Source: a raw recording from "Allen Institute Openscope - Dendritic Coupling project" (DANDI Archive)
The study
Mice are habituated to Gabor-patch sequences and natural movies whose patterns are violated in later sessions. The project asks whether coupling between apical dendrites and cell bodies depends on how well visual input matches predictions.

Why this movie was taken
It is one recording of many, not chosen for what it shows, and may be uneventful. An awake, head-fixed female mouse (621602, Rbp4-Cre;Camk2a-tTA;Ai93, 164 days old), free to run on a wheel, expresses GCaMP6f in layer 5 pyramidal neurons; brightening reports calcium rises. Two planes of the anteromedial visual area were recorded simultaneously by two-photon: left, nominal depth 9 µm, aimed at apical dendrites; right, 309 µm, aimed at cell bodies. A bright cell can ghost at the same spot in the other panel. Blank screen 0-9.9 s, then regular 'rotate' Gabor sequences to 42.5 s (four 0.3 s images plus 0.3 s blank, every 1.5 s), no violations. Mean running speed was 31-46 cm/s at about 4-15 s, 0-6 at 15-25 s, then 13-35 to the end. Motion-corrected and denoised by the authors; 3 raw frames (11.2 Hz) averaged per frame, about 0.27 s each, so fast events are blurred. Contrast is fixed but separate per panel, gamma 0.7. Scale not recorded; orientation may be rotated or mirrored.

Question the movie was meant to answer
Does fluorescence in each plane change over time, where, and is any change related to the visual stimulus, to running or to the other plane?

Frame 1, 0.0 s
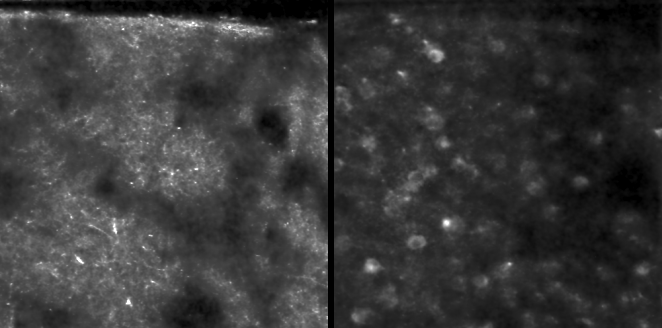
Layer 5 pyramidal neurons in a higher visual area are being watched at two ends of the same cell type. Their cell bodies lie deep and each sends an apical dendrite toward the pia, where it branches into a tuft in layer 1. From other work, tufts receive much long-range and feedback input while basal dendrites receive more local and feedforward drive. Calcium enters the soma mainly with spikes, and the tuft through synaptic input, local dendritic spikes or back-propagating action potentials. The experiment asks how tightly the two compartments are coupled as visual input meets or breaks expectation; here the sequences will be regular.

In the superficial plane, GCaMP6f fills a dense felt of fine processes, with short bright segments and points that are probably dendrites cut lengthwise or across; the dark gaps are probably blood vessels or their shadows. In the deep plane, several somata appear as rings because the indicator is largely kept out of the nucleus. A few stand out, including one compact bright spot beside a dimmer soma, perhaps a dendrite in cross-section.

The screen is blank, so any activity now is not evoked by the Gabors. One frame cannot separate raised calcium from strong expression, so this serves as a baseline.

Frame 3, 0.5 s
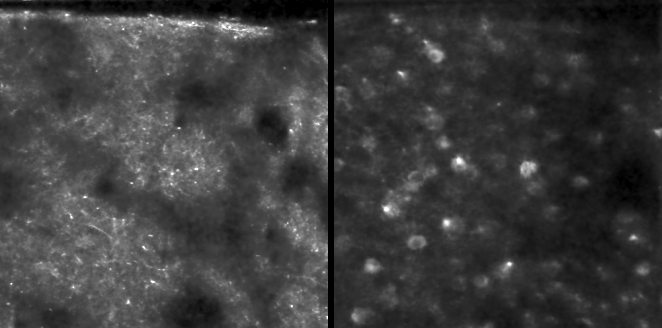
Without any visual pattern on the screen, a few layer 5 neurons have begun to fire. One soma rises from near background to among the brightest, faintly at 0.3 s and strongly by 0.5 s. Two others light up over the same steps, each as a dim cell body with a compact hot spot at its edge, and small spots brighten lower in the plane. A rise this quick is what GCaMP6f reports when spikes open voltage-gated calcium channels. The edge spots are probably the base of an apical trunk, or another cell's dendrite passing by. Most neighbours, including the clear ring-shaped soma, stay steady, so this is sparse activity.

The superficial plane changes just as sparsely. Three separated bright segments fade together, two nearly gone and the third well down by 0.5 s, probably as earlier calcium is cleared, while a few isolated points brighten and the surrounding felt holds steady. The segments' initial brightness was therefore activity, not just expression, and fading in step suggests branches of one tuft or shared input. None of these processes can be traced to the active somata, so the two planes' changes show neither coupling nor uncoupling.

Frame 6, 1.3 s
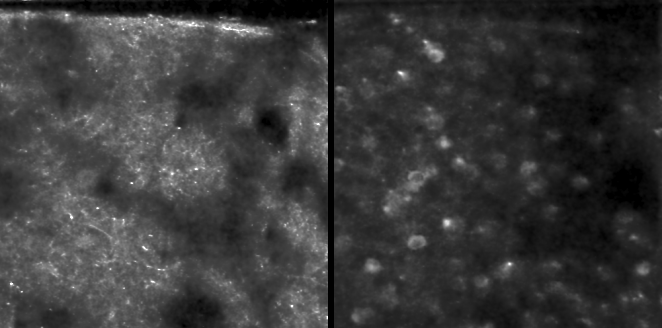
The few layer 5 neurons that had just fired are now returning toward rest. The soma that had risen fastest is dimmer by 0.8 s and close to its neighbours by 1.3 s, and the two cells with edge spots fade over the same period. A fall over several hundred milliseconds fits a short burst that has ended, with pumps and exchangers clearing calcium while GCaMP6f releases what it had bound. The ring-shaped soma and several others hold steady, so tissue movement is an unlikely cause.

The deep background also darkens slightly. The fall is largest in the darkest, cell-poor tissue, so a drop in background light explains it better than calcium leaving fine processes. One small spot, probably a dendrite in cross-section, brightens as the somata fade.

In the superficial plane the felt barely changes and only isolated points flicker, one brightening near the edge. The somatic decline has no clear tuft counterpart, and with the screen blank these events are not Gabor-driven.

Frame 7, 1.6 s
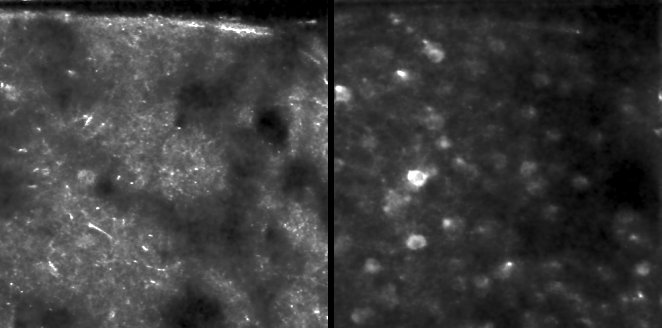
Two layer 5 somata fire abruptly, and many processes near the pia light up in the same step. One cell goes from a dim ring to the brightest soma in the deep plane within about 0.3 s, its nucleus still slightly darker; another, at the plane's edge, rises sharply with a hot spot on its margin. Such jumps probably reflect bursts of spikes. The clear ring-shaped soma, steady until now, brightens modestly, while most neighbours do not change.

In the superficial plane, several separate processes brighten along their length, including a long curved one, which fits calcium entering whole tuft branches. Long fibres along the surface edge also brighten, while the mouse is still barely moving. Back-propagating spikes, tuft spikes or shared input could each produce the tuft signal, and 0.27 s frames cannot show which compartment led. The new faint ring there matches the brightest soma's position, so it is almost certainly a ghost; the glow matching the edge soma may be one too. The elongated segments have no such match. The blank screen rules out a Gabor response.

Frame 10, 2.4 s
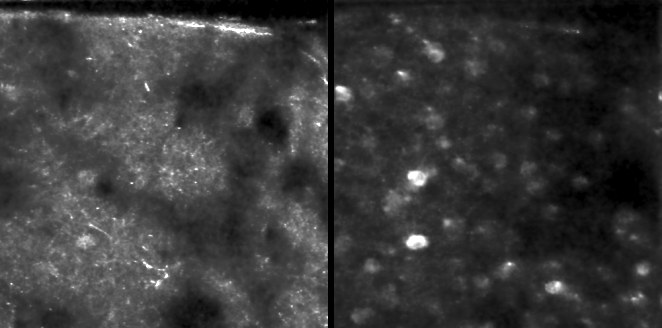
Layer 5 firing passes from one small set of cells to another, still without any visual pattern on the screen. The brightest soma climbs further by 1.9 s, and the ring-shaped soma below it jumps with it until both lose their dark nuclei to display saturation. They then decline slowly, and the nuclei begin to reappear by 2.4 s. As they fade, a third soma lower in the plane rises over two or three steps, suggesting that its spikes accumulate rather than arrive in one burst.

Near the pia, activity spreads further by 1.9 s, when about thirty separate segments and points are lit. Most of the short ones have faded strongly by 2.1-2.4 s while the somata remain bright. In V1 layer 5 neurons, calcium signals rise and decay more slowly in the soma than in the dendrites (PMC6974354), though these segments may belong to other cells. A branched process then lights up across its forks, fitting a branch-wide event. It rises alongside the third soma but cannot be traced to it. The second blurred patch is the ring-shaped soma's ghost. The surface fibres stay bright throughout.

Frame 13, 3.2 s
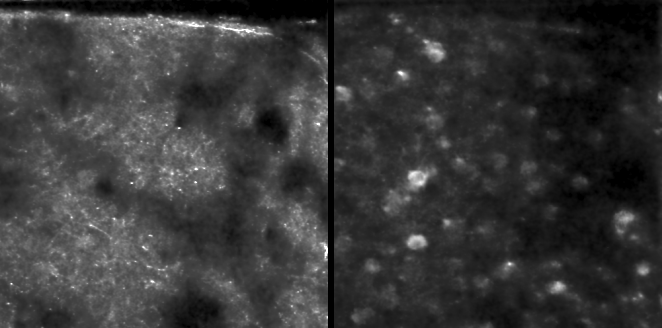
Calcium is being cleared from the recently active layer 5 neurons while a new one starts to fire, still with a blank screen. The two brightest somata and the third, lower soma dim step by step, and dark nuclei return in the first two as the display leaves saturation. Near the right edge, a dim soma stays low through 2.9 s and then brightens abruptly at 3.2 s as a ring, which fits a burst of spikes. A compact spot on its margin had already brightened at 2.7 s and eased back before the soma rose, so it may be another cell's dendrite, or a local event in this cell's own.

Near the pia, the branched process falls to scattered points by 2.9 s while the somata are still bright, again fitting faster clearance in thin dendrites. The blurred patches fade with their deep somata, supporting the ghost reading. A short segment at the superficial plane's edge lights up at 3.2 s, in step with the new soma but not at its matching position, so it is probably not a ghost; whether the two belong to one cell is unknown.

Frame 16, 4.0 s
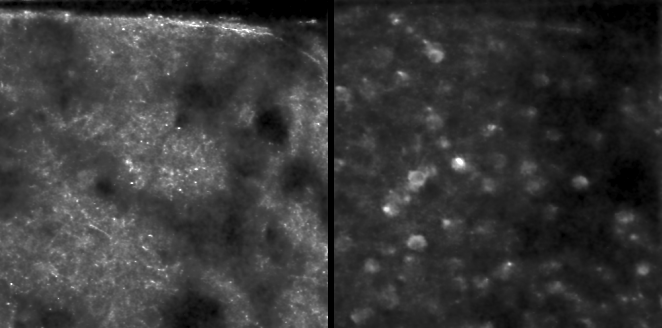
Spontaneous firing keeps moving between small groups of layer 5 neurons, with the screen still blank. A compact spot on a dim cell beside the brightest soma rises at 3.5 s, peaks at 3.7 s and then eases, while its cell body brightens much less. The spot may be the base of that cell's apical trunk or another cell's dendrite. Two other somata rise at 3.7 s, and a neighbour jumps from dim to the brightest in the plane at 4.0 s, probably with a burst of spikes. Meanwhile the earlier active cells, including the right-hand soma, keep clearing calcium.

Near the pia, the edge segment fades at 3.5 s and is gone by 3.7 s, ahead of that soma, again fitting faster dendritic clearance. Part of the new cluster of points at 4.0 s matches the newly bright soma's position and is probably its ghost. Other points in it lie just beside that position, so some tuft calcium may be mixed in.

Fast running is reported from about 4 s, but similar turnover came earlier, so this is not yet evidence for a running effect.

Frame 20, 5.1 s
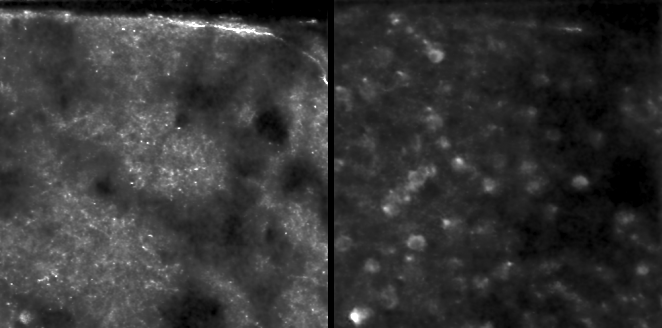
Layer 5 firing keeps turning over cell by cell during fast running, still without a visual stimulus. The soma that led at 4.0 s stays bright to 4.3 s, then clears its calcium gradually. As it fades, one neighbour peaks at 4.3 s, and another builds over 4.5-4.8 s before easing. A compact spot below the ring-shaped soma jumps at 4.3 s while that soma holds steady, so it is probably another cell's dendrite. By 5.1 s a soma at the plane's lower corner jumps to brightest, probably with a burst. The matching superficial patch is its ghost.

Near the pia, sharp points beside the leading soma's ghost keep brightening to 4.5 s, after that soma has passed its peak, and several unmatched points join them in the same step, so tuft calcium is likely there. A thin process fades, and separate short segments light up by 5.1 s. Long fibres along the surface edge brighten for the second time. They were equally bright at about 2-3 s while the mouse barely moved, so running is not required; calcium entry or a focus shift could each explain them. The deep streak is probably their ghost.

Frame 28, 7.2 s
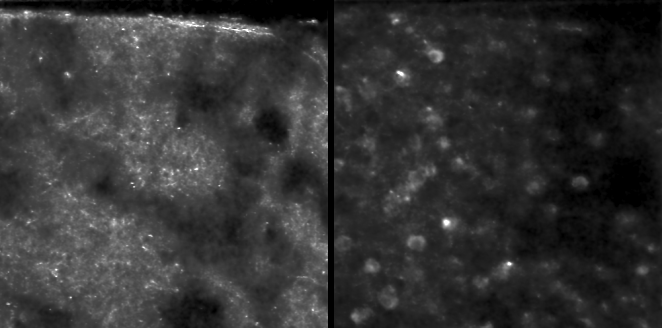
Layer 5 firing keeps rotating through small groups during fast running, still without a visual stimulus. The corner soma partly clears its calcium by 5.9 s, fires again to near its first peak at about 6.4 s, and only then fades; the row of somata and their neighbours dim. By 5.9 s three separated somata have risen together: one at the left edge, one right of centre, and one below the row, whose marginal spot saturates. Shared input or chance could align them. The first two fade by about 7.0 s, while the spot stays bright as its dim cell body falls. Rising together suggests an apical trunk base, though glow from a neighbouring dendrite could mimic this. Other compact spots jump at 7.0 and 7.2 s, one on the margin of a soma lower in the plane.

Near the pia, the earlier short segments fade by 5.9 s. The new patches at 5.9 and 7.2 s match deep spots, so they are probably ghosts; a separate point at 7.2 s has no match and may be dendritic. The surface fibres and the matching deep streak dim together from 6.4 s despite continued fast running. Having also brightened before it, they do not follow running in any simple way.

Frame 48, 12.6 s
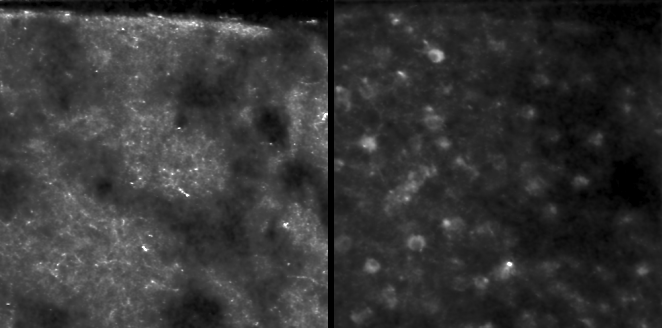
The blank screen gives way to the first Gabor sequences without a visible plane-wide response in layer 5, and few new cells start firing even though the mouse runs at about 40 cm/s. One cell on the left rises slightly by 9.9 s, is strongly lit at 10.7 s with thin processes radiating from its body, and still glows at 12.6 s. Calcium has probably spread through its proximal dendrites during sustained or repeated spiking. Because its rise coincides with stimulus onset and may precede it, one event cannot show that the pattern drove it. A soma lower in the plane, with a hot spot on its margin, brightens about every two seconds, near 8.6 s on the blank screen and near 10.4 and 12.6 s during the sequences, so its repeated firing does not need the pattern. The soma right of centre peaks near 9.1 s and then clears, while the saturated spot below the row also fades.

Near the pia, four separated segments are strongly lit at 12.6 s with no matching bright deep somata, so ghosts are unlikely and tuft calcium fits. They could be branches of one cell or share input, possibly visual. Somata outside the plane could still be firing. The surface fibres remain dim.

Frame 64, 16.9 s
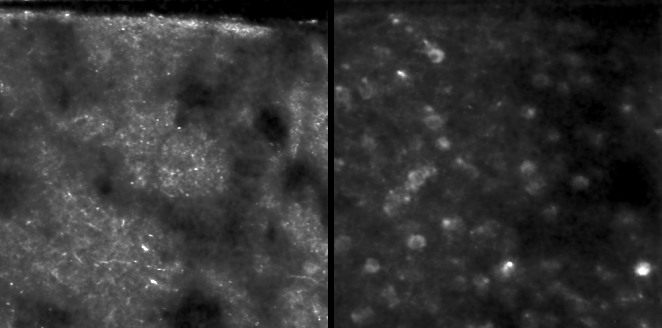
Tuft branches near the pia fire together as the mouse slows from about 15 s and the Gabor sequences continue. Three separated segments that were lit together at the start of the movie light up together again at 14.7-15.2 s, along with one of the segments from 12.6 s, and are nearly gone by 15.8 s. None matches a bright deep soma, so this is probably tuft calcium rather than ghosts. Their joint return suggests branches of one cell or a repeated common input; in V1 layer 5 neurons, transients usually fill the whole apical tuft (PMC6974354). The sequence had begun at 14.4 s, so neither the pattern nor the slowing can be assigned as the cause. From 15.5 s, another of the 12.6 s segments brightens with a neighbouring one, and both stay lit to 16.9 s.

In the deep plane, the left-hand cell lit at 10.7 s clears its calcium over several seconds, without renewed brightening at each sequence, so the pattern probably does not drive it reliably. A dim soma right of centre jumps at 16.1 s and eases. A cell near the lower right edge flickers at 16.3 s, then jumps to saturation by 16.9 s, probably with a burst. The hot-spot soma lower in the plane fades to about 15 s and relights by 16.9 s with glow over its body, fitting a trunk base.

Slowing does not silence the network; one transition cannot establish a running effect.

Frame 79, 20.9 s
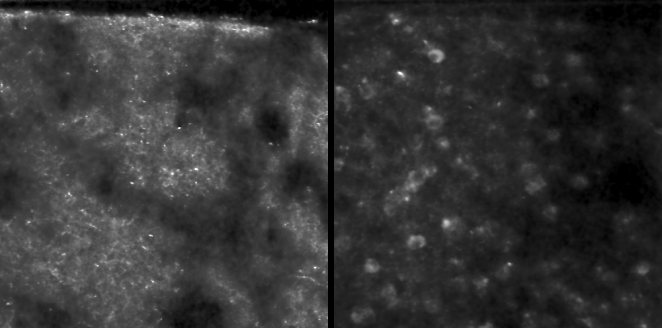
Layer 5 activity thins out while the mouse is nearly still and the Gabor sequences continue. The cell near the lower right edge clears its calcium from saturation to a dim ring, and the lower-plane soma's hot spot fades together with its glow. New events are brief and single: a compact spot near the right edge flashes at 17.4-17.7 s, the soma right of centre, lit earlier at 5.9 and 9.1 s, jumps at 18.2 s, and a left-side soma rises at 18.7 s, all largely cleared by 19.5 s. None brightens again with the next sequences, arguing against reliable pattern-driven responses in these cells.

Near the pia, the two tuft segments lit since about 15.5 s fade from 18.2 s. A short segment and a cluster of points light at 18.2 s, two other segments at 18.7 s, and a branched cluster near the edge by 19.3 s. None matches a bright deep soma, so these are probably real dendritic events. The point at 20.3 s does match a brightening deep spot and is probably its ghost.

The quiet by 20.9 s could reflect lower arousal, but it lags the slowing by several seconds. New firing was just as sparse around 9-15 s, during fast running, so stillness alone does not explain it.

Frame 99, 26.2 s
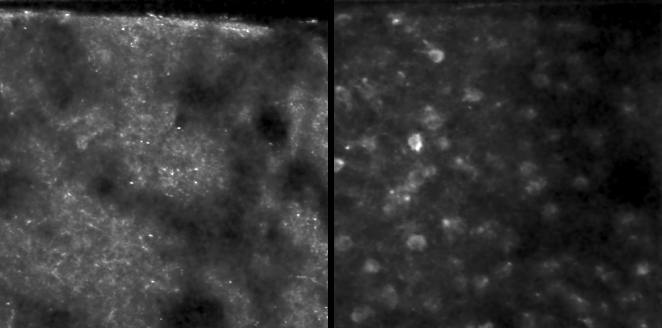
Layer 5 stays quiet through most of the mouse's stillness, then several cells fire together soon after running resumes. From 20.9 to 25.4 s, the compact spot near the upper ring-shaped soma clears its calcium, one soma toward the surface edge brightens at about 22 s and fades slowly, and near the pia two unmatched segments flash at about 21.9 s. Little else happens although Gabor sequences keep arriving, so the pattern alone recruits few of these cells. Between 25.2 and 26.2 s, a left-edge soma rises strongly over several steps and a barely visible soma then becomes the brightest in the deep plane. Another soma and small spots beside the row brighten less. Shared arousal or running-related input could align them, but similar groups formed earlier and this is one transition. Two ring-shaped somata show filled nuclei without comparable brightening, so a focus shift may contribute there.

Near the pia, the new ring matches the brightest soma and is its ghost. Points lit near the far edge have no bright deep match, so they probably report dendritic calcium, but cannot be tied to these somata.

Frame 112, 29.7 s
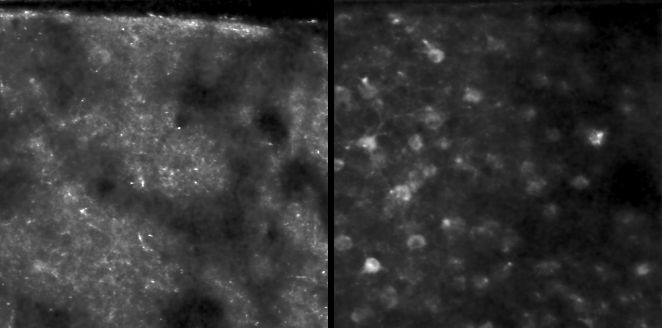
Layer 5 activity continues as a relay among a few cells while the mouse runs and the Gabor sequences repeat. The soma that led at 26.2 s clears most of its calcium by 26.8 s, and its superficial ghost vanishes. At 27.8 s the left-hand cell, the one lit at stimulus onset, brightens again. It stays bright for about two seconds and fine processes extend from its body, which fits repeated spiking that loads proximal dendrites. A spot above a dim neighbour saturates just after it; that soma brightens with it by 28.6 s, consistent with a trunk base joined to it. At 28.4 s the process beside the upper ring-shaped soma lights abruptly, with about three times the rise of the soma itself. Either calcium is concentrated in that dendrite or the process belongs to another cell. The row cell just above the lowest one builds next, and two distant somata jump at 29.7 s. These staggered starts suggest heightened excitability during running more than one shared drive, though this remains a guess.

Near the pia, one process lights at 29.2 s and other short segments by 29.7 s. They lack bright deep matches, so they probably report dendritic calcium, but their parent cells are unknown.

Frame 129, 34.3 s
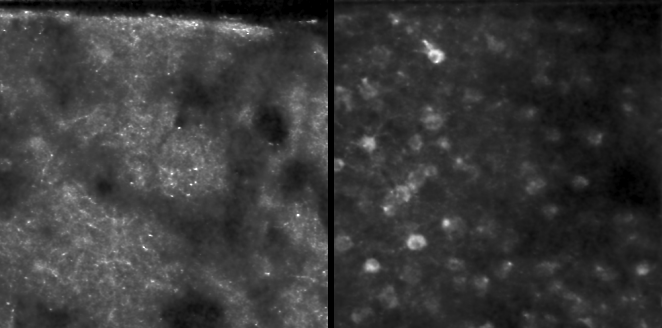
Layer 5 firing during running now includes a sustained episode. The left-hand cell, lit since 27.8 s, brightens further from 31.3 to 33.5 s before losing much of its signal by 34.3 s, so that it has stayed lit through about four Gabor sequences. Single bursts here clear within a second or two, so renewed spiking probably kept calcium entering. A soma below it, which jumped at 29.7 s, saturates by 30 s, falls, and recovers partly at 31.5-32.6 s. The saturated spot above its neighbour fades with the attached soma from 32.6 s, supporting a trunk base. The row cell just above the lowest one eases, rebrightens at 32.6 s, then dims. By 34.3 s the upper and lower ring-shaped somata rise together. The process beside the upper one rises with it, this time less than the soma does; filled nuclei are not the main change, so spiking fits better than a focus shift.

Near the pia, the segments lit at 29.7 s mostly fade within one to three seconds. A string of points lights from 31.3 to 32.6 s beside the left-hand cell's blurred ghost but extends beyond it, so some tuft calcium is likely. The new somatic pair has no clear tuft counterpart.

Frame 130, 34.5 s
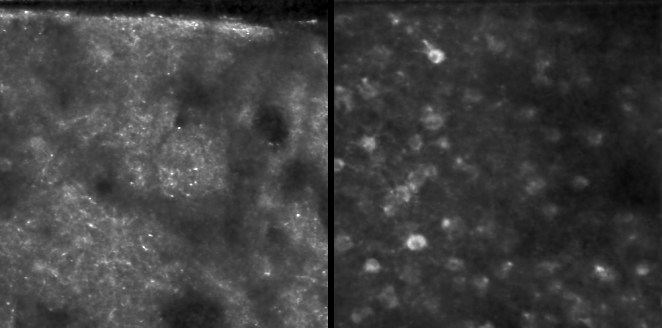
The pair of layer 5 somata that rose together is already separating. The upper ring-shaped soma starts to clear its calcium, and the process beside it loses about 60% of its rise against about a third in the soma, whereas the lower ring-shaped soma still brightens a little. Faster clearance in a thin dendrite would fit, but this is one step, and the process may not be part of that cell. The left-hand cell keeps declining, with no sign of renewed spiking.

A soma near the lower right, dim at 34.3 s, brightens abruptly with a hot spot on its body, probably through a burst of spikes. Near the pia, a point just beside this soma's position was already strong at 34.3 s, a step before the soma's main rise. It is too bright for a ghost, so it probably reports dendritic calcium, perhaps in a branch of the same cell. Another isolated point brightens without any deep match.

The background of both planes also rises by nearly the same amount everywhere, including vessel shadows and the empty margin outside the tissue. That is added light rather than calcium, and is no evidence that the planes are coupled. One such step during running and Gabors cannot be assigned to either.

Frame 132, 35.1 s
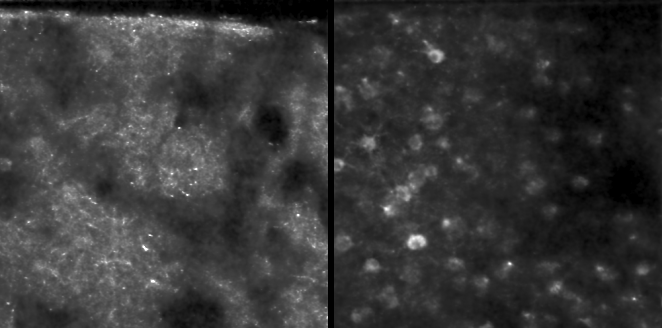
Layer 5 activity moves on to other cells, while the pair that rose together separates further. The upper ring-shaped soma keeps clearing its calcium, but the lower one peaks at 34.8 s and stays bright, so it probably goes on spiking. The left-hand cell and the lower-right soma with the hot spot also fade. A soma far to the right near the surface edge brightens by 34.8 s and partly eases by 35.1 s. In that second step the lowest cell of the row rises with a bright spot on its margin, alongside another soma in the lower plane and two compact spots. Its row neighbours barely change, so the drive is probably cell-specific.

Near the pia, the two segments that were lit together from 15.5 to 18 s light together again by 35.1 s, with a third that shared the 12.6 s event. None matches a bright deep cell, so they probably report dendritic calcium. A set of branches that returns in step points to one tuft or a recurring shared input, but the parent cells are unknown. The point beside the hot-spot soma's position is nearly gone by 35.1 s while that soma still glows. The uniform background in both planes is falling back.

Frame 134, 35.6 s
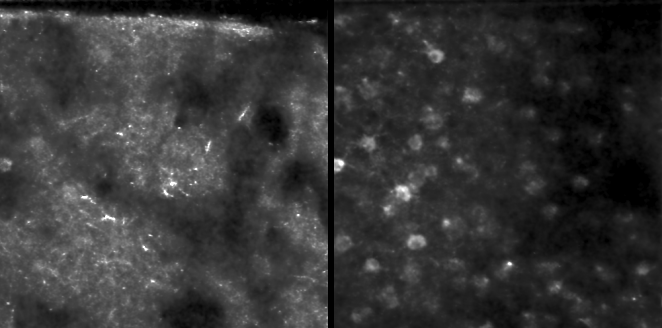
Layer 5 firing shifts to new cells, and several processes near the pia light up over the same two steps. The left-edge soma jumps to near saturation by 35.3 s, probably with a burst, and holds. By 35.6 s the row cell just above the lowest one brightens, as does a separate, previously dim soma farther toward the surface edge. Meanwhile the lowest cell's marginal spot dims and the lower ring-shaped soma finally clears calcium, so its spiking has probably slowed.

Near the pia, two neighbouring segments light up at 35.3 s, while two distant elongated ones begin faintly and strengthen by 35.6 s, when clustered points join them. None matches a bright deep soma, so tuft calcium is likely; the left-edge soma's ring is a ghost. Such spread suggests shared input or several branches of one cell. A sequence starts near 35.4 s, but the first segments rise about then or earlier, so a visual trigger is unproven.

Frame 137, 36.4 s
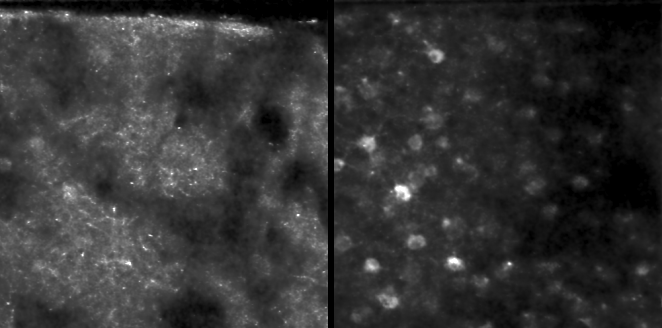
Layer 5 firing is handed on again, while the tuft activity that had spread near the pia collapses. The left-edge soma and the soma toward the surface edge clear calcium as the row cell climbs to saturation by 36.1 s. Lower in the plane, a barely visible soma appears at 35.9 s and saturates at 36.1 s, suggesting spikes accumulating over two steps. A soma near the lower edge, silent until now, follows by 36.4 s, and the left-hand cell brightens modestly. A point lights along a thin process reaching toward the left-edge soma as that soma fades; it may be its dendrite or one crossing it.

Near the pia, the elongated segments and clustered points dim at 35.9 s and mostly vanish by 36.4 s. Separate points flicker on at 36.1 s without bright deep matches, probably dendritic calcium. The patch over the row cell is its ghost, and the bright segment near the newly saturated soma's position may be partly one. All this falls within one Gabor sequence, but a single pass cannot show stimulus drive.

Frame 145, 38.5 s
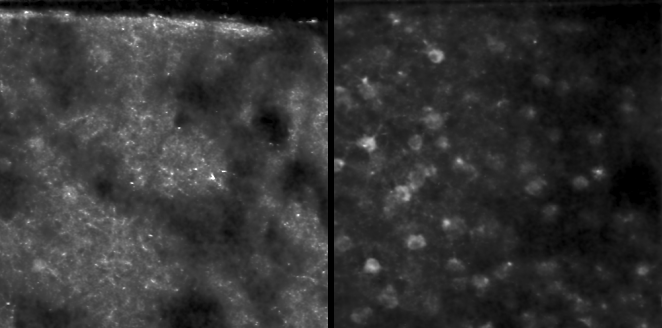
Layer 5 spiking passes back to the left-hand cell as the previously leading somata clear calcium. That cell, already rising modestly by 36.4 s, saturates by 37.2-37.5 s with fine processes visible from its body, then fades from 38.3 s. Its rise began before the sequence due near 36.9 s, so the pattern is unlikely to have started it. The lower soma falls to a dim ring by 37.2 s, while the row cell declines more slowly, perhaps because it keeps spiking at a low rate. The right-hand soma rises and eases between 37.2 and 38.3 s, and a compact spot beside it brightens at 38.5 s.

Near the pia, the previous points fade and the felt is quiet until two neighbouring segments, one apparently forked, light by 38.3 s and persist. They match no bright deep soma, so calcium probably entered a local group of tuft branches. They light just before the next sequence is due, arguing against a response to its onset. The new patch at 37.2 s is the left-hand cell's ghost.

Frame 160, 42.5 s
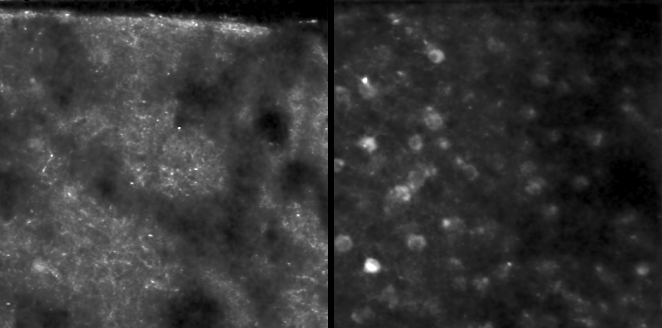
Layer 5 now shows repeated and single bursts side by side while running and regular Gabors continue. A soma below the left-hand cell, active earlier at about 30 s, saturates by 39.1 s, loses nearly half its signal by 40.9 s, then jumps back at 41.2 s and is easing again at 42.5 s. This fits two bursts, with calcium from the first not yet cleared, more than steady firing. In the same step, a ring-shaped soma beside the left-hand cell, the one that led at 26.2 s, jumps and has largely cleared by 42.5 s, fitting one burst. Both rise just before the sequence due at 41.4 s, so that onset did not trigger them. The trunk-base spot saturates at 39.9 s, eases, then rebrightens with a slight glow in its soma.

Near the pia, the paired segments vanish by 39.1 s. The thin process beside the left-hand cell's ghost, also lit at 31-33 s, brightens from about 41 s and stays lit as the ring-shaped soma clears. It had stayed dim while the left-hand cell saturated near 37.2 s, so it follows neither soma closely. The patches over the saturated soma and spot are ghosts.

Overall, both planes change cell by cell, without a demonstrated link to Gabors, running or each other.

